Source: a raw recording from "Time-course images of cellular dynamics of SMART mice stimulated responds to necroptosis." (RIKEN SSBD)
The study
The authors use transgenic mice expressing SMART, an ECFP/Ypet FRET sensor built on an MLKL fragment, and film cultured peritoneal macrophages and embryonic fibroblasts. Cells are untreated or given cell-death stimuli, some with a RIPK3 inhibitor or lacking Ripk3 or Mlkl.

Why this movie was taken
It is the stimulated wild-type case, to set beside untreated, RIPK3-inhibited and Ripk3-/- macrophages. Primary macrophages received 1 µM BV6 (IAP inhibitor) and 20 µM zVAD (caspase inhibitor); when, relative to this clip, is unknown. Left, grey: summed CFP + FRET fluorescence. Right: FRET/CFP ratio, designed to rise with RIPK3-MLKL activation, relative to bright pixels in the first two frames (blue 0.8 or less, cyan 0.95, green 1.1, yellow 1.25, red 1.4 or more; grey, too dim). Hue is unreliable in dim areas and at moving edges; bleaching is not corrected. Widefield, 60x, 37 °C, small crop, 0.107 µm/pixel (each panel about 43 µm wide). 30 frames at a listed 5 min interval, unconfirmed by timestamps: 0 to 145 min of clip time, an excerpt with unknown start from a 120-frame recording.

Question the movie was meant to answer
Does the FRET/CFP ratio change in macrophages given BV6 and zVAD, in which cells and when, and how does it relate to any change in shape or brightness?

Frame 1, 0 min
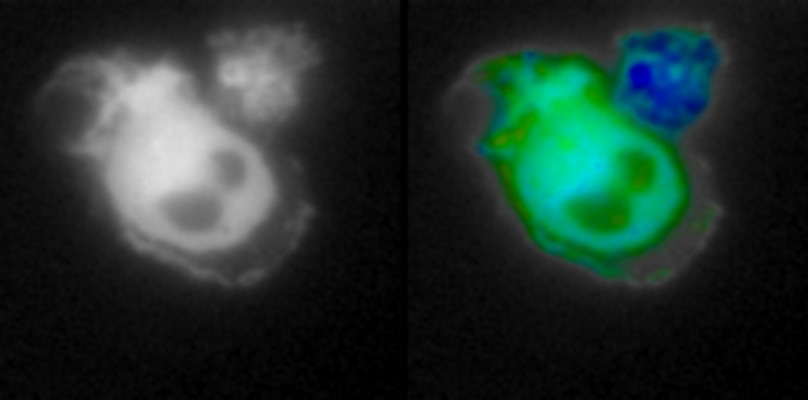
These are peritoneal macrophages expressing SMART, in which an MLKL fragment links ECFP and Ypet. In cell lines its FRET rises only when RIPK3-activated MLKL oligomerises and moves to the membrane, and the sensor need not bind those oligomers itself (PMC6203740). Macrophages normally restrain this pathway: IAPs ubiquitinate RIPK1 and favour survival signalling, while caspase-8 blocks necroptosis, in part by cleaving RIPK1. BV6 depletes IAPs and zVAD blocks caspases, so in other work RIPK1, often driven by autocrine TNF, can assemble with RIPK3. RIPK3 then phosphorylates MLKL, which oligomerises and permeabilises the plasma membrane. The experiment asks whether the sensor reports that step, and whether it does so before the cell swells or leaks.

The large macrophage still looks intact: it retains bright cytosolic sensor and extends thin, ruffled lamellae from both ends. Two rounded compartments in its body hold less sensor; they are probably two nuclei or two lobes of one, though a large vacuole cannot be excluded from this frame. Its cytosolic ratio, about 1.0, is a baseline largely set by the normalisation, so it cannot show whether signalling has already begun. The smaller, dimmer, rough-edged neighbour reads lower, about 0.9. It may differ in sensor level, autofluorescence, cell type or health, so low ratio alone does not prove less RIPK3 activity.

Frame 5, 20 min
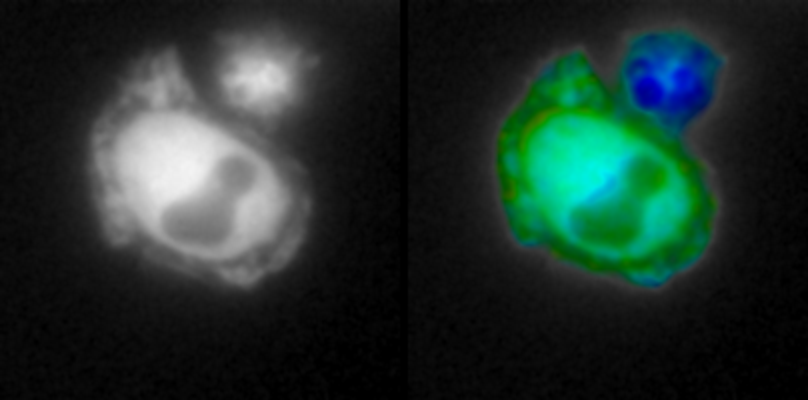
The large macrophage is still remodelling its cortex, with no sign of necroptotic signalling or lysis. By 5 min it has pulled in both lamellae, leaving thin spikes and a compact body. By 15 min it pushes out rounded folds, and by 20 min a ruffled skirt nearly surrounds it. Retraction followed by renewed spreading suggests working, actin-driven motility. The loops at 15 min could be ruffles, macropinocytic cups or small blebs, but they do not persist. The body brightens as it rounds while its total signal hardly changes, so it is probably thicker, and the retained sensor argues against a large membrane leak.

Its cytosolic ratio stays near 1.0; slightly higher values at the moving rim are not reliable evidence of local MLKL activation.

The two sensor-poor compartments have closely matching ratios and look continuous by 20 min, as expected for lobes of one nucleus or overlapping nuclei, though merging vacuoles remain possible.

The neighbour draws in its rough edge, losing about a third of its bright area while becoming about a quarter brighter, so it is probably rounding too. Its ratio drifts slightly lower, opposite to the expected RIPK3 response.

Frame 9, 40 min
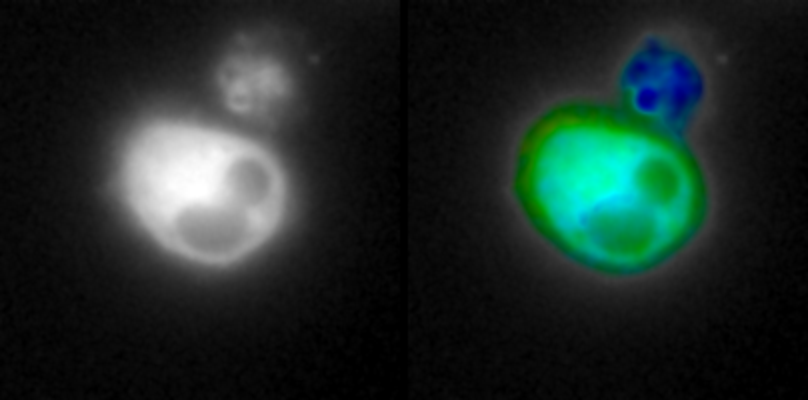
The large macrophage stops spreading and rounds up, losing its ruffled skirt before the sensor reports any clear RIPK3-MLKL activation. The skirt is patchy by 25 min and largely withdrawn by 30 min. A few folds remain on one side at 35 min, and by 40 min the outline is smooth. This probably reflects loss of protrusive actin and adhesion, with cortical tension drawing the cell into a taller shape; early swelling could also smooth the surface, but the main body does not widen. The cytosol stays bright, arguing against major leakage, and its ratio stays near 1.0. The slightly higher rim follows the cell's thin edge and is weak evidence of signalling.

The sensor-poor compartments are separated by cytosol at 25 min, so their continuity at 20 min was probably overlap. The smaller one varies in apparent size without steady growth, which fits a turning nucleus better than a swelling vacuole.

The neighbour dims abruptly, by about a third between 20 and 25 min, and then shows ring-like vesicles, with a brief bright spot at 35 min. It may be flattening out again after its contraction, or have shifted in focus; its ratio stays low.

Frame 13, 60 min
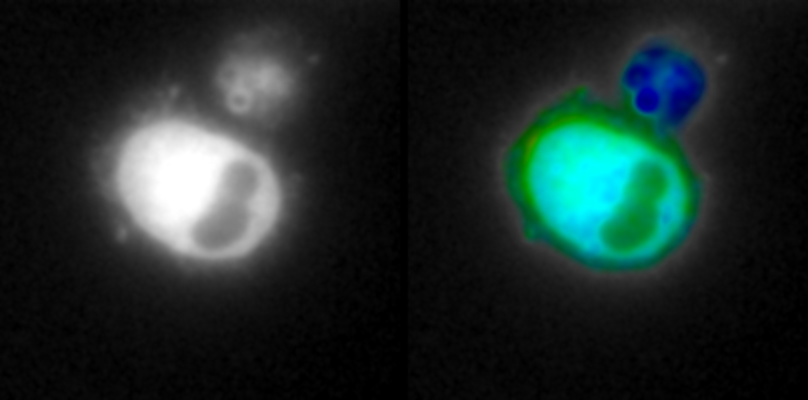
The large macrophage becomes more compact and is still holding its sensor, with no sign yet of the FRET rise expected from RIPK3-MLKL activation. Its body brightens while its outline shrinks slightly, as expected if it is drawing up into a thicker shape. That fits rounding better than swelling and argues against major leakage. Faint, short projections appear around the edge from about 50 min and are clearer at 55 and 60 min. They are probably retraction fibres or small renewed ruffles, though tiny blebs or shed vesicles are possible. A sensor-poor notch at the margin at 45 min is gone by 50 min, perhaps a passing fold or vacuole.

The cytosolic ratio slips from about 0.99 to 0.96, opposite to activation. Macrophages lacking Ripk3 drift down in the same way, so acceptor bleaching or another RIPK3-independent change is likely.

The sensor-poor compartments stay joined as a two-lobed shape from 50 min and narrow slightly, so a turning lobed nucleus or touching nuclei is the likeliest reading. The neighbour keeps its ring-like vesicle and low ratio.

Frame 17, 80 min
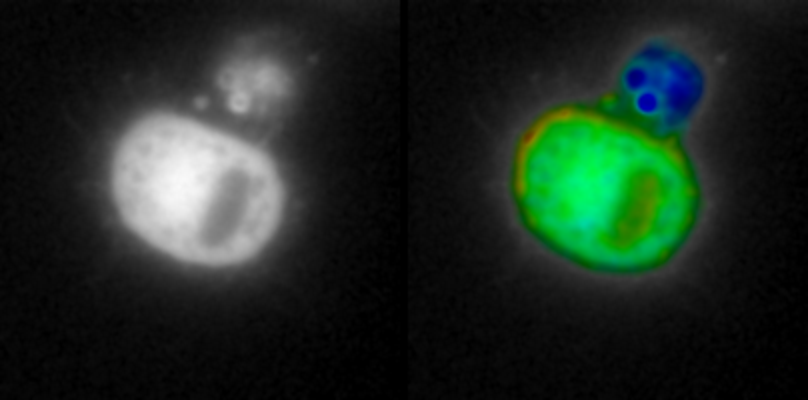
The large macrophage now shows the change the sensor was built to report: its FRET/CFP ratio turns upward through the whole cytosol, from about 0.97 at 70 min to 1.0 at 75 min and 1.05 at 80 min. The low-sensor nuclear region rises too. The reversal of the earlier drift, absent in the neighbour, argues against bleaching and fits RIPK3-driven MLKL activation, although this movie alone cannot prove RIPK3 dependence. The rim stays higher than the cytosol by about the same margin as before the rise, so it gives no separate evidence of activation at the membrane.

The surface changes first. Its thin projections lengthen and branch through 70 and 75 min, looking more like active protrusions than retraction fibres. By 80 min most are gone, and the body is smoother and about a tenth wider than at 70 min, from early swelling that uses up folded membrane or from flattening. A round, sensor-filled body about 1.5 µm across now lies beside it, probably a pinched-off vesicle or a remnant of a projection. The cytosol has dimmed since 65 min and dark specks, probably vesicles or organelles, appear in it. The cell's total signal has fallen only about 5%, so spreading or dilution explains the dimming better than leakage, and the cell has not burst.

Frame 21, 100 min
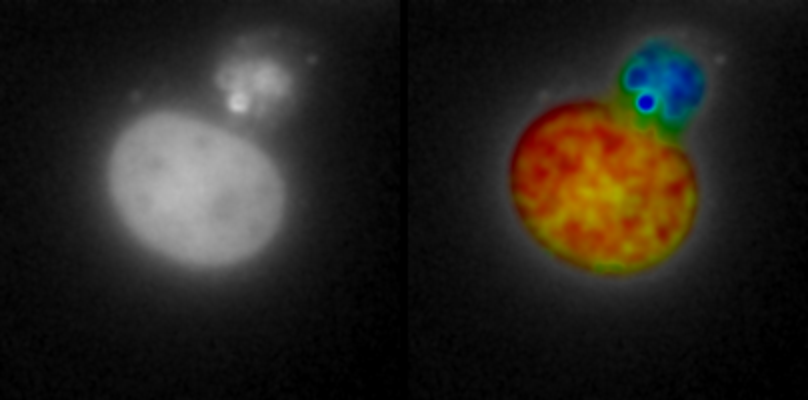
The large macrophage reaches strong sensor activation while still holding most of its sensor. Its FRET/CFP ratio climbs from about 1.05 at 80 min to 1.16 at 85 min and 1.35 at 90 min, rising fastest after 85 min, and is near the display ceiling at about 1.4 by 95 min. Its cytosol dims steadily, by about 30% from 80 to 100 min, but the total signal over the cell falls only about 16%. Much of the dimming is therefore probably dilution or redistribution of sensor as the cell swells or flattens, with slow leakage or reduced emission possible. The smooth outline barely grows and there is no visible burst, so MLKL activation clearly precedes any gross loss of the membrane barrier.

The sensor-poor compartment, probably the nucleus, shortens from 85 min and nearly blends into the cytosol by 100 min. Sensor may be entering through a failing nuclear envelope; in other necroptotic cells the nuclear membrane fails before the plasma membrane (PMC6203740). Cytosolic dimming and defocus could also reduce the contrast.

The round body beside the cell is still there at 85 min; at 90 min a similar bright patch briefly bridges the gap to the neighbour and then fades, perhaps a drifting vesicle or a short tether.

The ratio eases to about 1.3 at 100 min, perhaps because pH, ions or energy loss affect Ypet. The neighbour's slight rise, strongest beside this cell, is probably spillover light.

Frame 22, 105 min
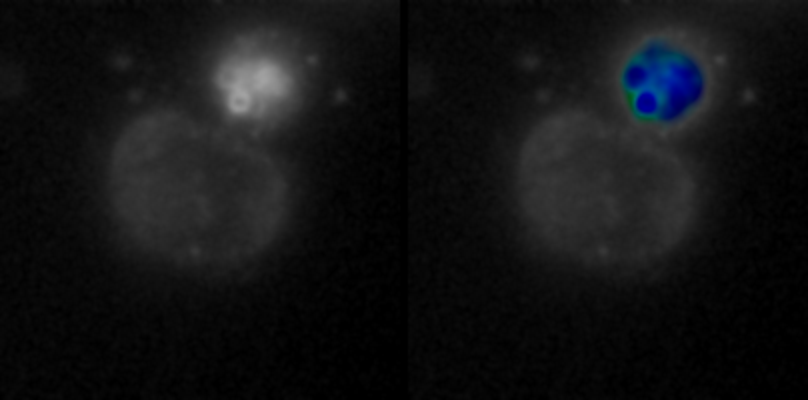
The large macrophage loses its membrane barrier. It loses about four-fifths of its remaining signal within this single 5 min interval, leaving a faint ghost with nearly the same outline. Bleaching or a general focus loss would not spare the neighbour, which stays visible with its vesicle ring sharp. The sensor is a large fusion protein, so its loss points to big openings rather than ion-sized leaks: an abrupt rupture without collapse. MLKL damage probably started this. What tears the membrane open afterwards is not shown; NINJ1 does so in several other lytic deaths but is reported not to be required downstream of MLKL (PMC12779560).

A few small fluorescent specks appear around the corpse, possibly fragments released by the rupture.

The ghost is too dim for a ratio, so its missing value does not mean RIPK3-MLKL signalling has stopped. The faint residue may be trapped sensor or autofluorescence.

The neighbour's raised ratio beside this cell largely vanishes with the sensor, supporting spillover. Its apparent brightness also drops by about a tenth as the large cell's glow disappears; it shows no activation.

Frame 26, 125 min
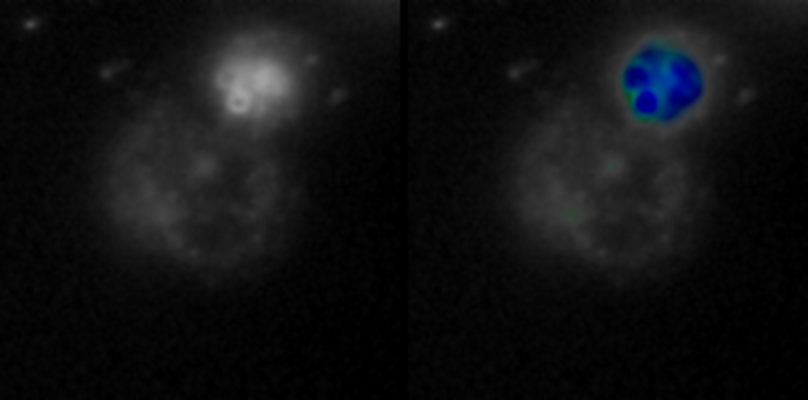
The large macrophage is now a corpse that settles rather than signals. Its last even haze of sensor thins by 110 min and the sharp margin blurs, leaving granular material within nearly the same footprint. The neighbour's ring stays crisp, so defocus alone is unlikely. Freely diffusing sensor has probably escaped, leaving sensor trapped on organelles or aggregates, or autofluorescent lysosomes. The lasting footprint suggests that cytoskeleton and attached membranes still hold the remains in place.

From 115 to 125 min a darker zone becomes clearer on one side, bordered by grains, and a central clump brightens slowly. The zone may be the remnant nucleus or simply emptied space; the clump could be collapsing organelles. Specks of measurable ratio barely clear the brightness cutoff and say nothing reliable about RIPK3-MLKL.

The neighbour keeps its shape, vesicle and low ratio, so rupture beside it triggers no visible response within 20 min. That could mean resistance, delay, or a cell that cannot report activation.

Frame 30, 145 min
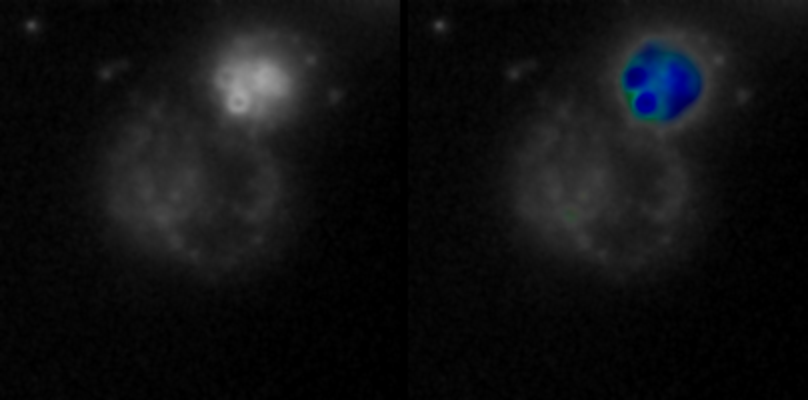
The large macrophage has finished dying, and its corpse is now nearly inert. The central clump disappears between 125 and 130 min, so my collapsing-organelle reading is weakened: it was more likely a loose fragment or vesicle that detached, burst or left focus. The remaining granules keep almost the same footprint and fade little, as expected for material held on cytoskeleton and membranes rather than free sensor. With the clump gone, the darker zone opens into a broad area bordered by a grainy rim. This may be the remnant nucleus, but emptied cytoplasm would look similar.

The neighbour keeps its ringed vesicles and low ratio 40 min after the rupture, so there is still no sign of spreading death or RIPK3-MLKL activation.

Overall, one macrophage rounded first, raised its ratio about 30 min before rupture, then lost its sensor. That order fits necroptosis; proof of RIPK3 dependence needs the inhibitor and knockout movies.

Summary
Macrophages normally keep necroptosis off: IAPs restrain RIPK1 and caspase-8 blocks the pathway, in part by cleaving RIPK1. BV6 and zVAD are known to remove both brakes, letting RIPK3 activate MLKL, which damages the plasma membrane. SMART's FRET should rise at that step.

Here, the large macrophage first behaves like a motile cell, retracting and re-extending ruffled lamellae until about 20 min. It then withdraws them and is smooth and rounded by 40 min, with its ratio near 1.0 and its sensor retained. Thin projections grow and branch up to 75 min. The ratio turns upward after 70 min, reaches 1.05 at 80 min and nears the display ceiling by 95 min. As it climbs, the cell becomes smoother, slightly wider and dimmer, but its total signal falls only about a fifth between 70 and 100 min. About four-fifths of the rest is lost by 105 min, probably through membrane rupture. A granular corpse keeps almost the same footprint to 145 min. The smaller neighbour persists with a low ratio.

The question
Yes, in one of two cells. The large macrophage's ratio rises from about 0.97 at 70 min to 1.05 at 80 min, 1.35 at 90 min and nearly 1.4 at 95 min. Rounding (25–40 min) precedes this rise. Modest dimming accompanies it, but the gross sensor loss comes only between 100 and 105 min, so the rise is not a by-product of rupture. The late plateau is less secure, and at 105 min the ghost is too dim to measure. The neighbour shows no sustained rise. A second treated wild-type macrophage follows the same order: rounding, ratio rise, then abrupt sensor loss. The untreated, RIPK3-inhibited and Ripk3-/- macrophages show no comparable rise, which supports RIPK3 dependence. With few cells and an unknown treatment time, typical timing and the responding fraction remain unknown.

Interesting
First, the macrophage rounds up at least 30 min before its ratio rises, then grows branching projections that mostly vanish as it rises. BV6/zVAD or RIPK1 signalling may alter actin and adhesion upstream of MLKL. RIPK3-inhibited and Ripk3-/- macrophages can also be rounded without any ratio rise, so rounding alone is not a sign of necroptosis. The sequence is clear, the cause a guess. Imaging an actin reporter in wild-type, Ripk3-/- and Mlkl-/- cells, with and without a RIPK1 inhibitor, would test this.

Second, the nuclear region loses contrast between 85 and 100 min, before the abrupt sensor loss, and does so in the second treated cell too. In other cells the nuclear membrane fails before the plasma membrane during necroptosis (PMC6203740). I am confident of the order, less so of nuclear failure, and the gradual dimming may be dilution rather than leakage. Faster imaging with dyes of different sizes and a nuclear-envelope marker could separate these steps. What completes rupture is open: NINJ1 is reported not to be required downstream of MLKL, and Siglec12 loss does not affect rupture in mouse cells (PMC12779560).

Third, the neighbour, with its ringed vesicles, survives 40 min beside the corpse. It could be resistant, delayed or merely autofluorescent. Its survival is clear, the reason unknown. Longer imaging, cell-type and RIPK3/MLKL staining, and non-transgenic controls would help.

